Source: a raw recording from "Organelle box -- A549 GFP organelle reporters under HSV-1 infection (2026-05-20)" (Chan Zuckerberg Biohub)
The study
Live A549 human lung adenocarcinoma cells, each well carrying one of eight GFP-tagged organelle markers, are filmed uninfected or after addition of mCherry-tagged herpes simplex virus 1 (HSV-1) at MOI 3. The archive is a collection of organelle and infection recordings; nobody chose this field for what it shows, and it may be uneventful.

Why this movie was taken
It is one of 16 infected fields with this marker; 9 uninfected fields come from well A5. Four panels show one field: top left, GFP-tagged RPL36 (ribosome marker), a maximum projection that may not span the cells' depth; top right, label-free phase; bottom left, viral mCherry, which fills infected cells; bottom right, Hoechst (DNA). The last three are single planes. Spinning-disk confocal, 0.349 µm per pixel, 8 frames at 0, 3, 6, 9, 12, 15, 18 and 21 h after virus addition. Cells can move, divide or detach unseen between frames. Fluorescence is reduced in size, with gamma 0.7 and fixed contrast; bright parts can saturate. Bleaching, drift and focus are uncorrected. Fields of one well may overlap and are not independent replicates.

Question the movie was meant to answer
What, if anything, happens to the RPL36 signal, cell shape, viral mCherry and DNA stain over 21 h after virus addition, and how does this compare with uninfected wells?

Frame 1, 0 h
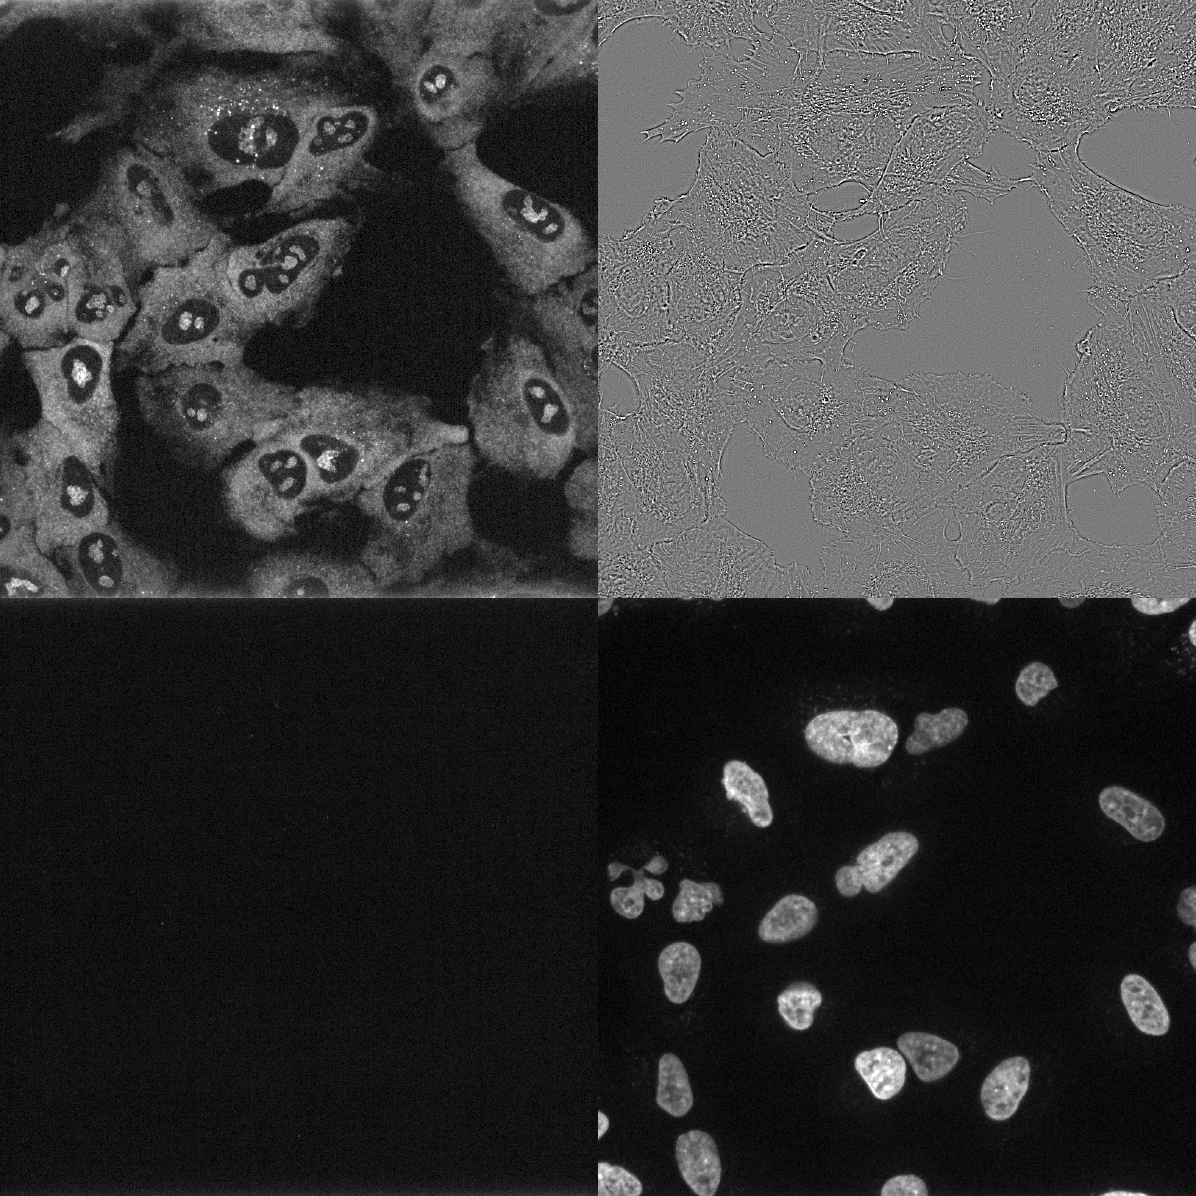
These A549 cells are making and using ribosomes normally, with no sign of viral gene expression yet. RPL36 is a protein of the large (60S) ribosomal subunit. It is made in the cytoplasm, imported into the nucleus and built into pre-60S particles in the nucleolus, which are then exported to translate mRNA. The GFP tag shows both ends of that route: one to several bright, irregular nucleoli per nucleus, a grainy cytoplasm full of ribosomes, and a dark nucleoplasm between them, as expected if subunits pass through quickly. The scattered cytoplasmic specks, densest around one very large nucleus, are unidentified; uninfected cells carry them too.

The cells are flat and spread, in a loose epithelial sheet with open gaps and thin lamellae at its free edges. Hoechst shows mostly oval nuclei with textured chromatin. One cell has a nucleus split into several lobes, and its neighbour and a cell in the centre carry nuclear buds. These cells remain spread and the lobes contain nucleoli, so earlier division errors are more likely than apoptosis. Uninfected fields also contain lobed nuclei at this time, so lobing is a trait of this cell line.

HSV-1 replicates in the nucleus and, in other work, disrupts nucleoli, marginalises host chromatin and degrades host mRNA while relying on host ribosomes. The blank mCherry panel is expected just after virus addition; it cannot show which cells have already taken up virus.

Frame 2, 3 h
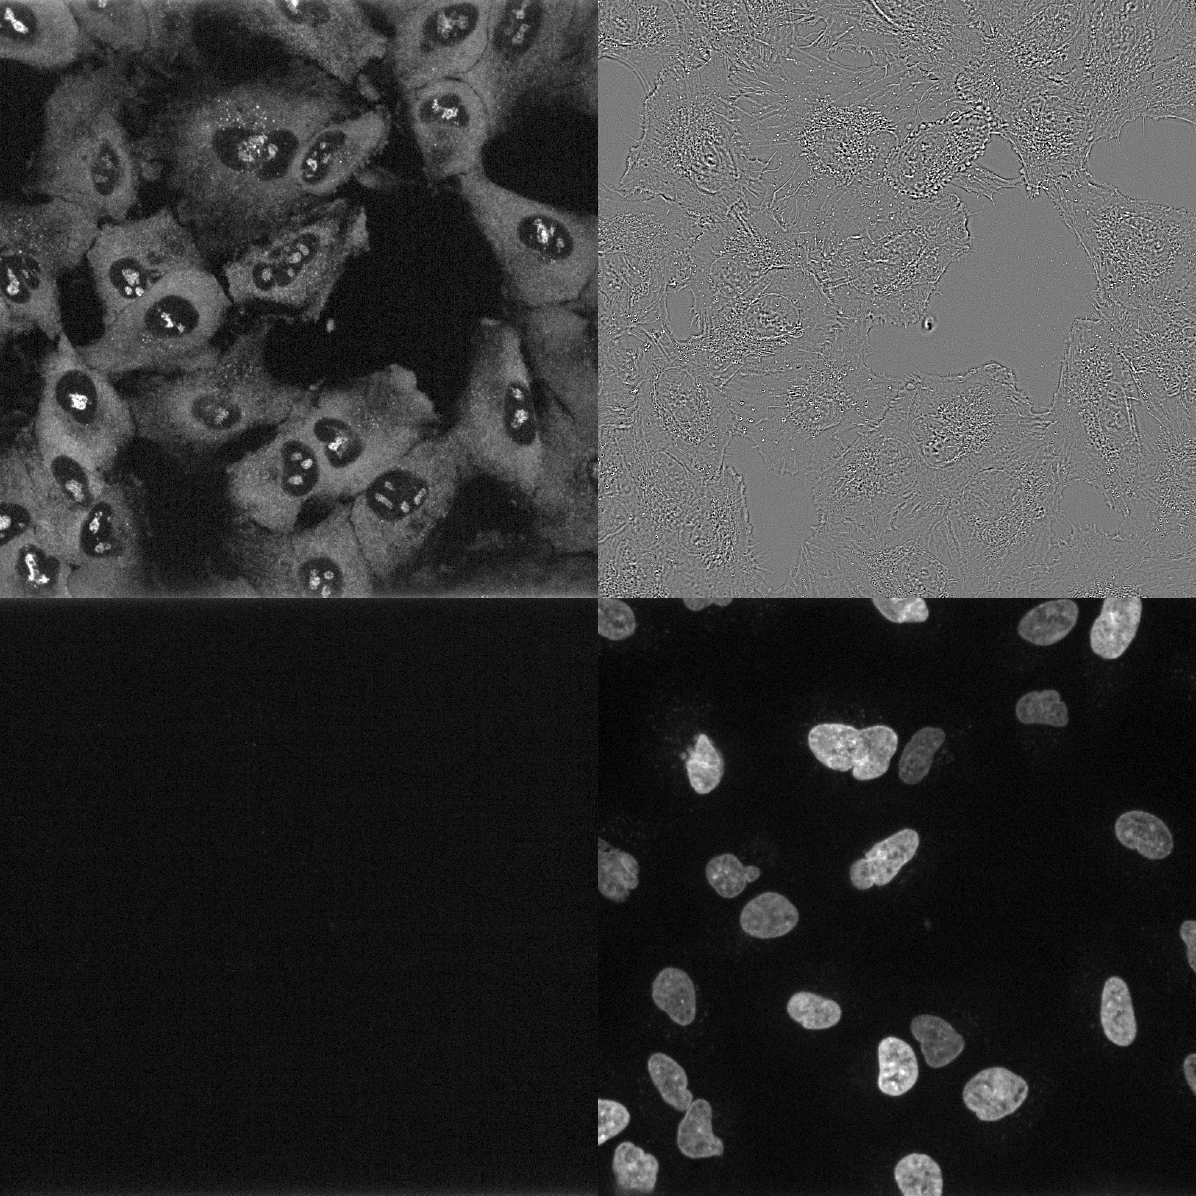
The cells are still making ribosomes and moving, with no detectable viral reporter at 3 h; mCherry remains blank. Virus may already be expressing its first genes, since a fluorescent protein needs time to accumulate and mature.

The main shift is in RPL36: in many cells the nucleoli now hold brighter, more sharply defined clumps over a somewhat dimmer cytoplasm. Uninfected fields do much the same over these 3 h, losing a similar share of cytoplasmic signal (about 13%) and in two of three fields gaining nucleolar contrast. The change is therefore probably recovery from handling, focus or bleaching rather than early infection, although more newly made RPL36 entering pre-60S assembly could still contribute. The nucleoli have not dispersed and the nucleoplasm stays dark.

Chromatin keeps its normal texture with no sign of margination. The cells stay flat while shifting position, turning their nuclei and reshaping their free edges.

The "very large nucleus" now shows a deep cleft, so it is probably two abutting nuclei or one bilobed nucleus.

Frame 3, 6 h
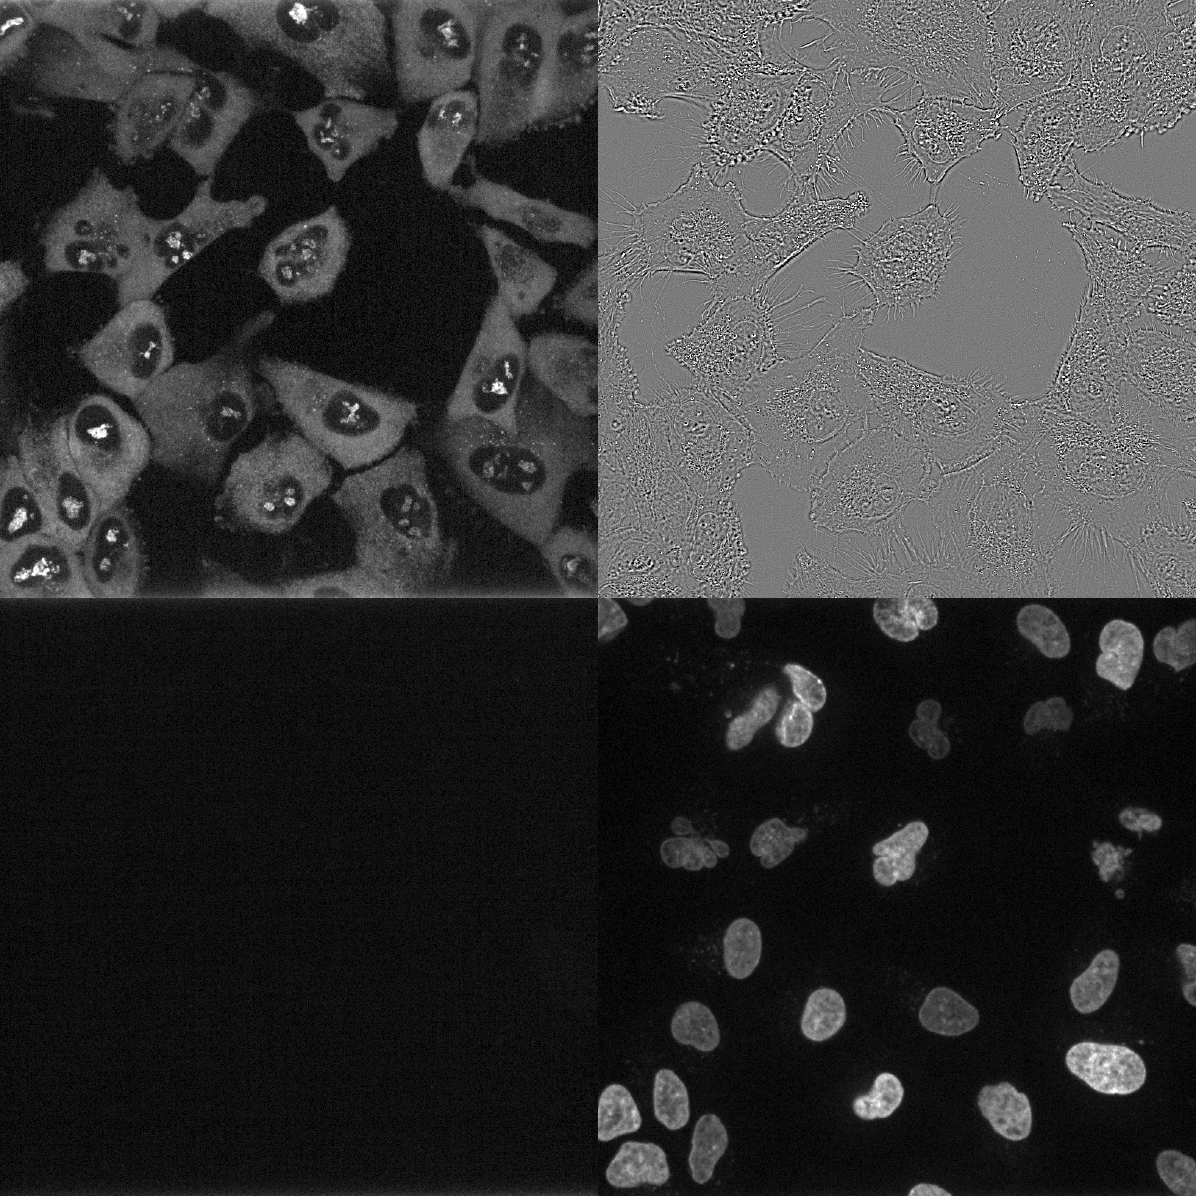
The sheet is losing spread area and cohesion. Many cells have pulled in their lamellae, leaving thin retraction fibres at their edges and wider gaps, and one central cell is now isolated. This probably reflects weaker adhesion or stronger actomyosin contraction. In the same 6 h, cells in uninfected fields spread and narrow their gaps, so the retraction goes with the infected well and is probably an early effect of the virus.

Viral gene expression has just crossed detection in one cell at the right margin. Its mCherry is barely above background, and it is also the cell with evenly spread RPL36 and no clear nucleoli. The other cells remain blank, so shape is changing ahead of the reporter across most of the sheet.

Most deeply lobed nuclei belong to the cells that were already lobed or budded at the start; only a few, such as one beside the central group, are newly indented. Contraction may fold these nuclei a little further. The large nucleus has probably opened into two lobes with brighter rims, though folded edges could mimic margination.

Where one cell with bright nucleoli sat beside the gap, two smaller cells now hold compact, irregular chromatin and little nucleolar RPL36. They are probably daughters still rebuilding nucleoli after an unseen mitosis; early death is less likely. Elsewhere, nucleoli persist and nucleoplasm stays dark, so RPL36 still reaches nucleoli without broad dispersal.

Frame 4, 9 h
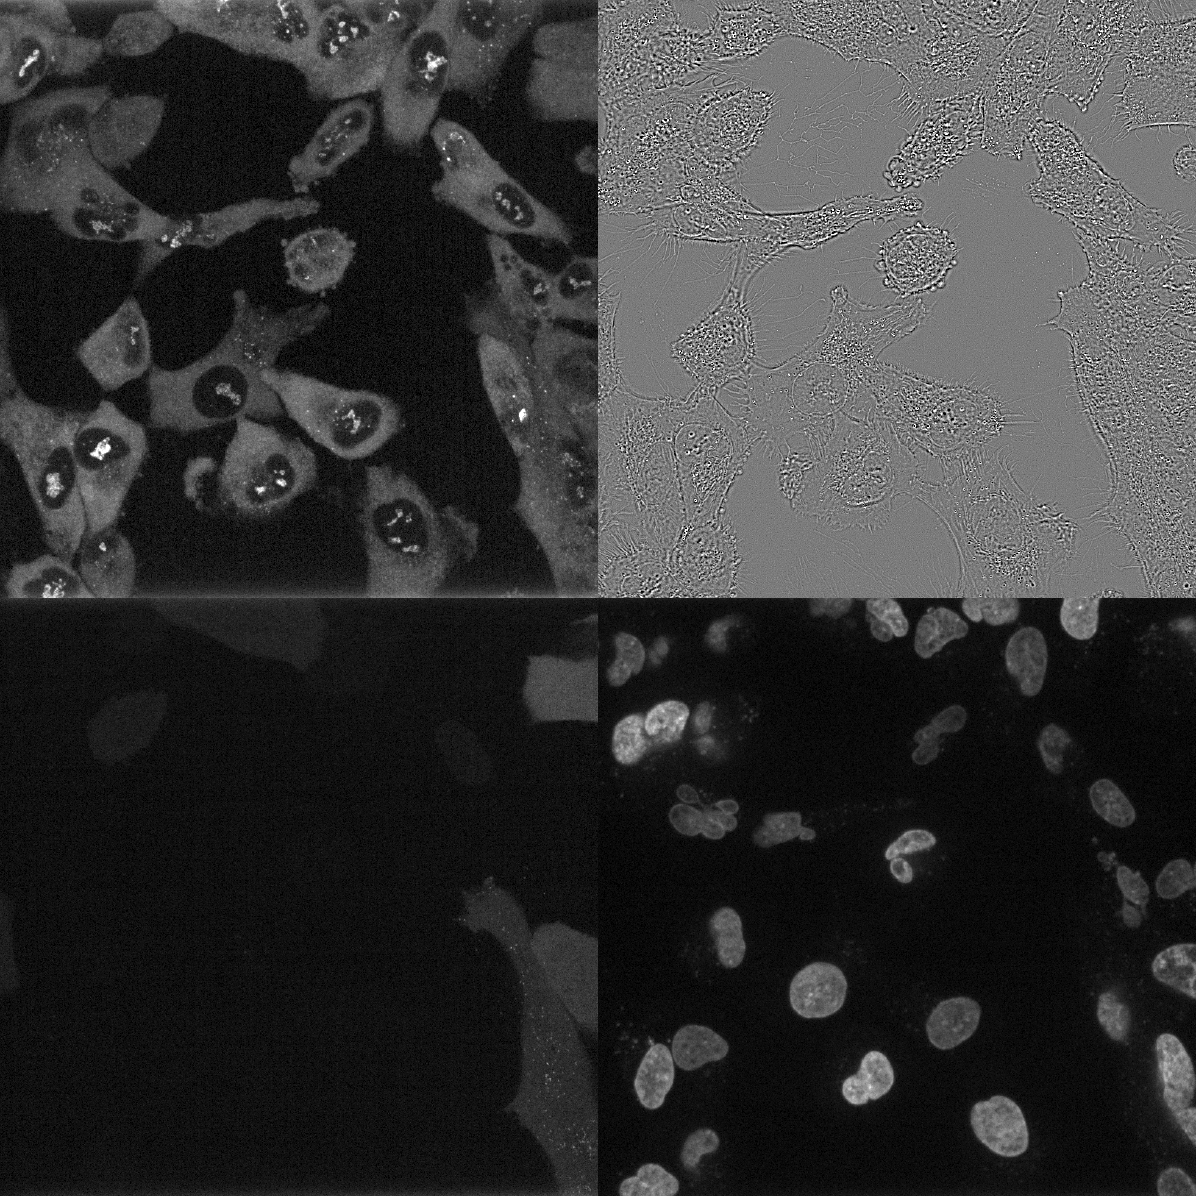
Viral gene expression is now obvious, but uneven: mCherry fills several cells, most strongly along the right side of the sheet, while most remain dark. At MOI 3 most cells should have met virus, so this probably reflects differing entry, onset or strength of expression; in other work onset varied by more than 3 h between cells even at MOI 5 [PMC5671993]. A dark cell is not proven uninfected. The brightest upper-right cell and a compact mCherry-positive cell at upper left show rather even RPL36 without prominent nucleoli, perhaps because nucleolar assembly is disturbed, although rounding or focus could hide nucleoli. An mCherry-positive cell at the top appears to retain them, as does its much fainter neighbour, so loss is not a uniform companion of the reporter.

The isolated central cell has rounded and blebbed, with cleft DNA and blurred nuclear RPL36 exclusion, and its mCherry is only at the limit of detection. Its strong contraction could be early infection, stress or early death. Other cells have stretched into thin processes, widening the gaps.

The presumed daughters now appear to have nucleoli, supporting recent mitosis; small DNA bodies beside one suggest missegregation. Marginated chromatin is still not evident.

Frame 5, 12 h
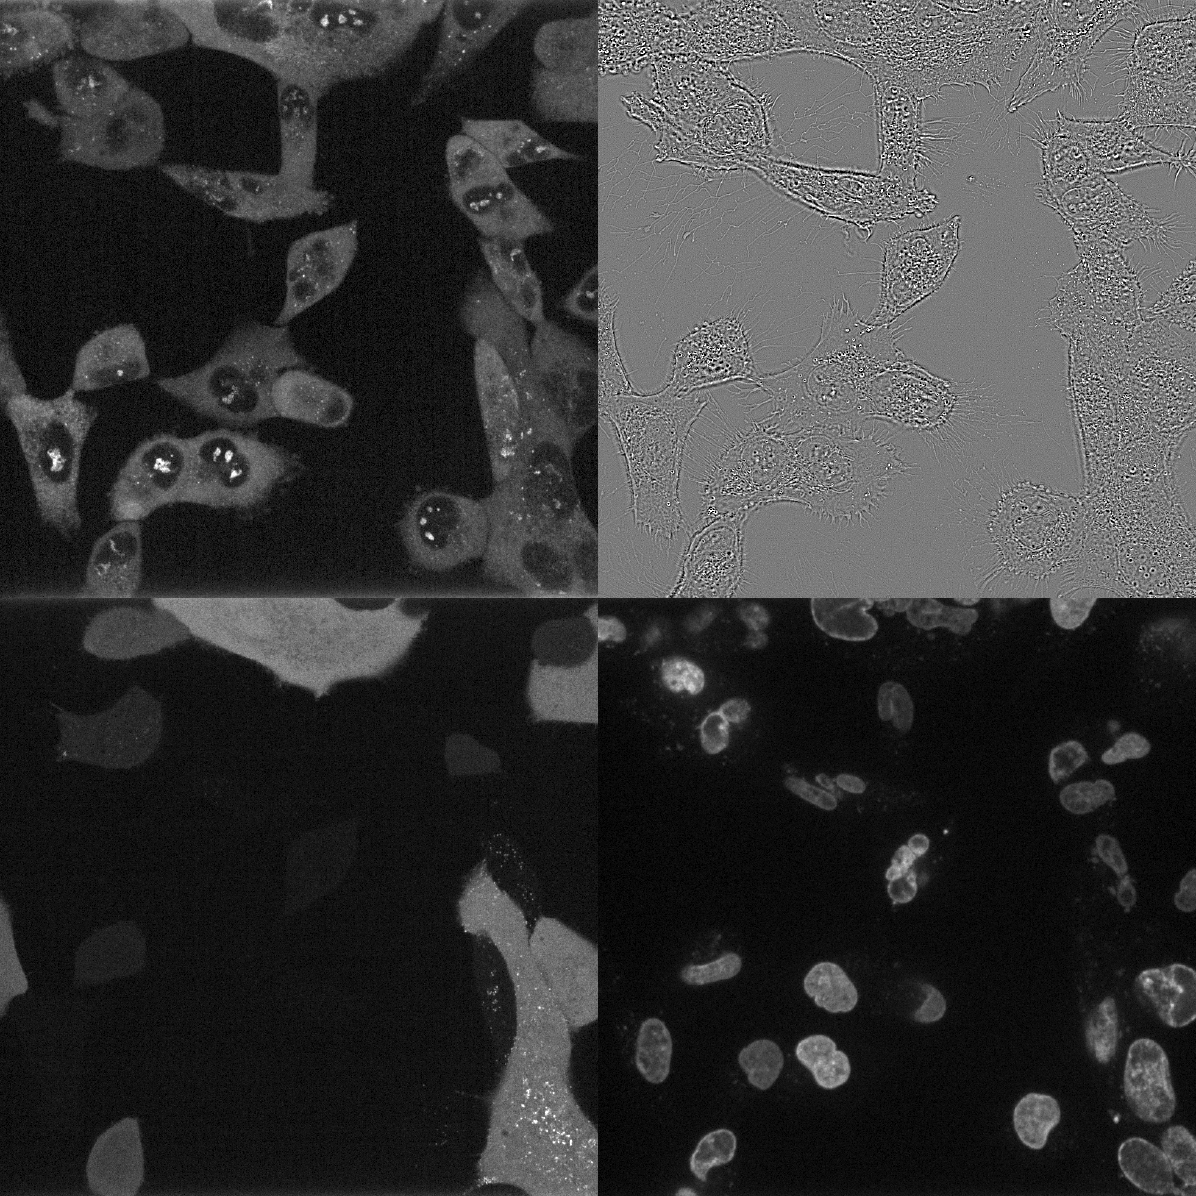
Infection is now advancing in a subset of cells: mCherry has risen strongly at the top and along the right, and appears weakly in several others, including the central cell. Some reporter-positive cells now show DNA rims around darker interiors, clearest at the top, lower left and right. This fits chromatin displaced by growing viral replication compartments, although folded nuclei could mimic some rims.

At the top, a strongly positive and a much fainter cell that met at a clear mCherry boundary 3 h ago now form one nearly even mCherry profile. It holds both a large rimmed nucleus and one with bright RPL36 nucleoli. Cell fusion would explain this, with the second nucleus at an earlier stage; a parallel rise in two overlapping cells is the alternative.

RPL36 still marks large nucleoli in several mCherry-dark cells. The mCherry-positive lower-left cell instead holds thin strands, probably a disrupted nucleolus. The link is imperfect, since a dark cell beside the central pair has lost its clumps, perhaps from focus or overlap. Persistent cytoplasmic RPL36 shows that the ribosome pool remains, not that translation is normal.

The cell that had rounded and blebbed has probably respread into a spindle with multilobed DNA and faint mCherry, so its contraction was reversible rather than committed death, and infection is now supported.

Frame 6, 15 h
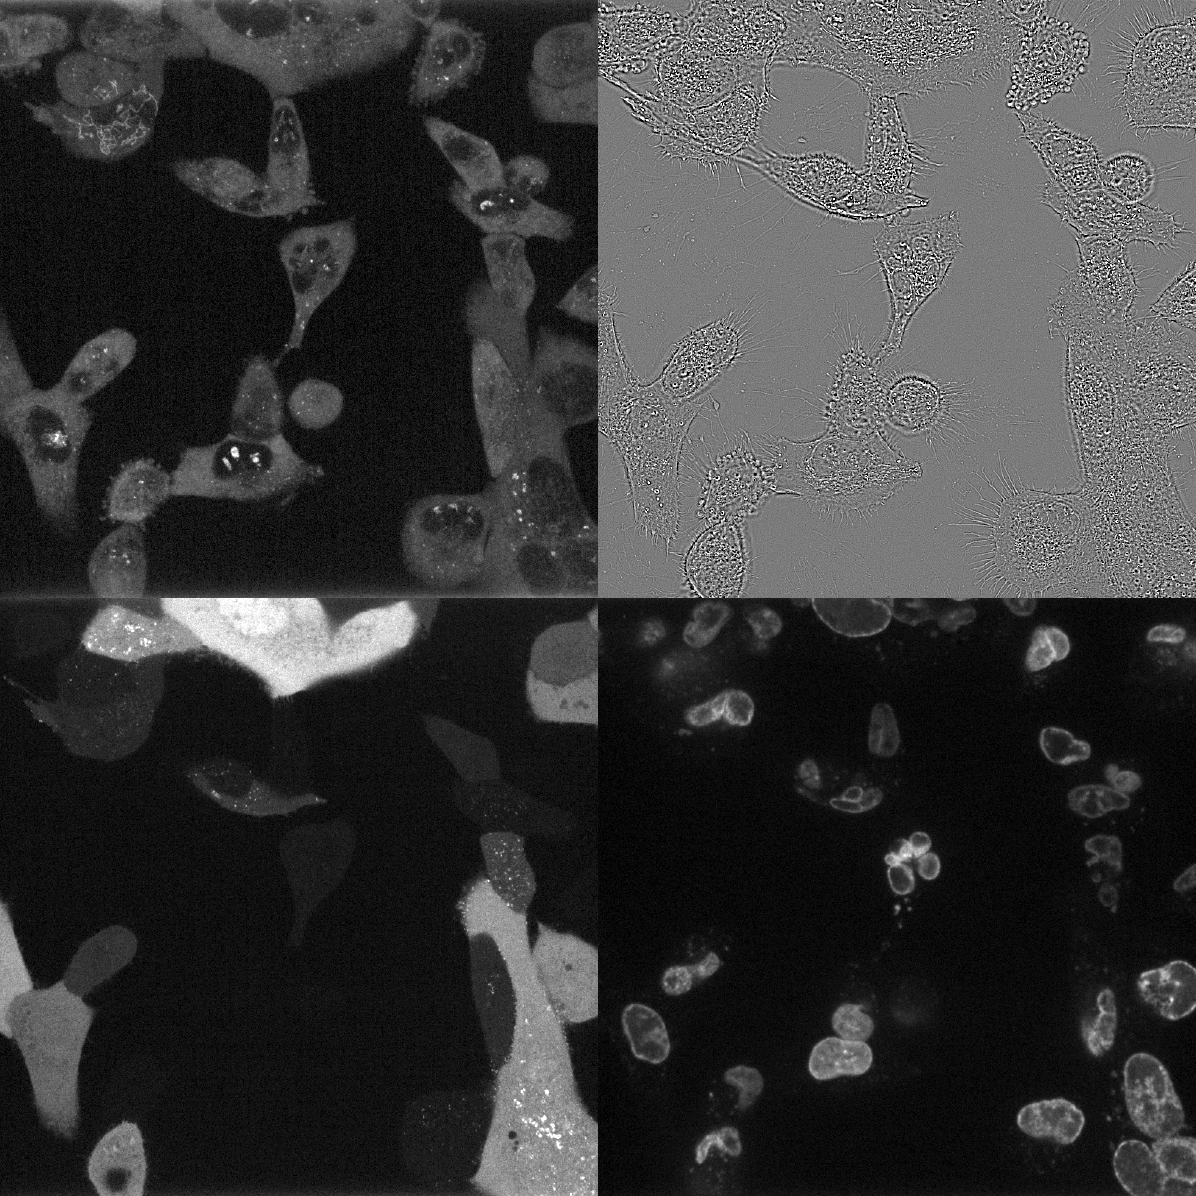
Infection is spreading through more of the sheet and remodelling nuclei. mCherry at the top has roughly doubled, and the profile there has largely lost its remaining bright RPL36 nucleoli, so their persistence at 12 h was a delay, or marked a nucleus at an earlier stage. The cell at the left edge has gone from barely above background to strong mCherry in 3 h, and its chromatin now forms a clear rim around a darker interior, yet a smaller nucleolus remains. Margination and nucleolar breakdown therefore need not coincide.

Rimmed chromatin is now common, as expected if viral replication compartments displace host DNA. In the lower-right cell, still only faintly mCherry-positive, DNA is beginning to shift to the edge while large nucleoli have become many small RPL36 spots, probably fragmentation. Here the two changes run together.

Of the abutting pair, one cell keeps bright nucleoli and the other has contracted and lost them, which supports two separate cells. A neighbour has rounded without detectable mCherry; early infection, stress or mitosis could explain this. An upper-left cell has gained RPL36-GFP threads of unknown identity, perhaps mislocalised or aggregated tagged protein.

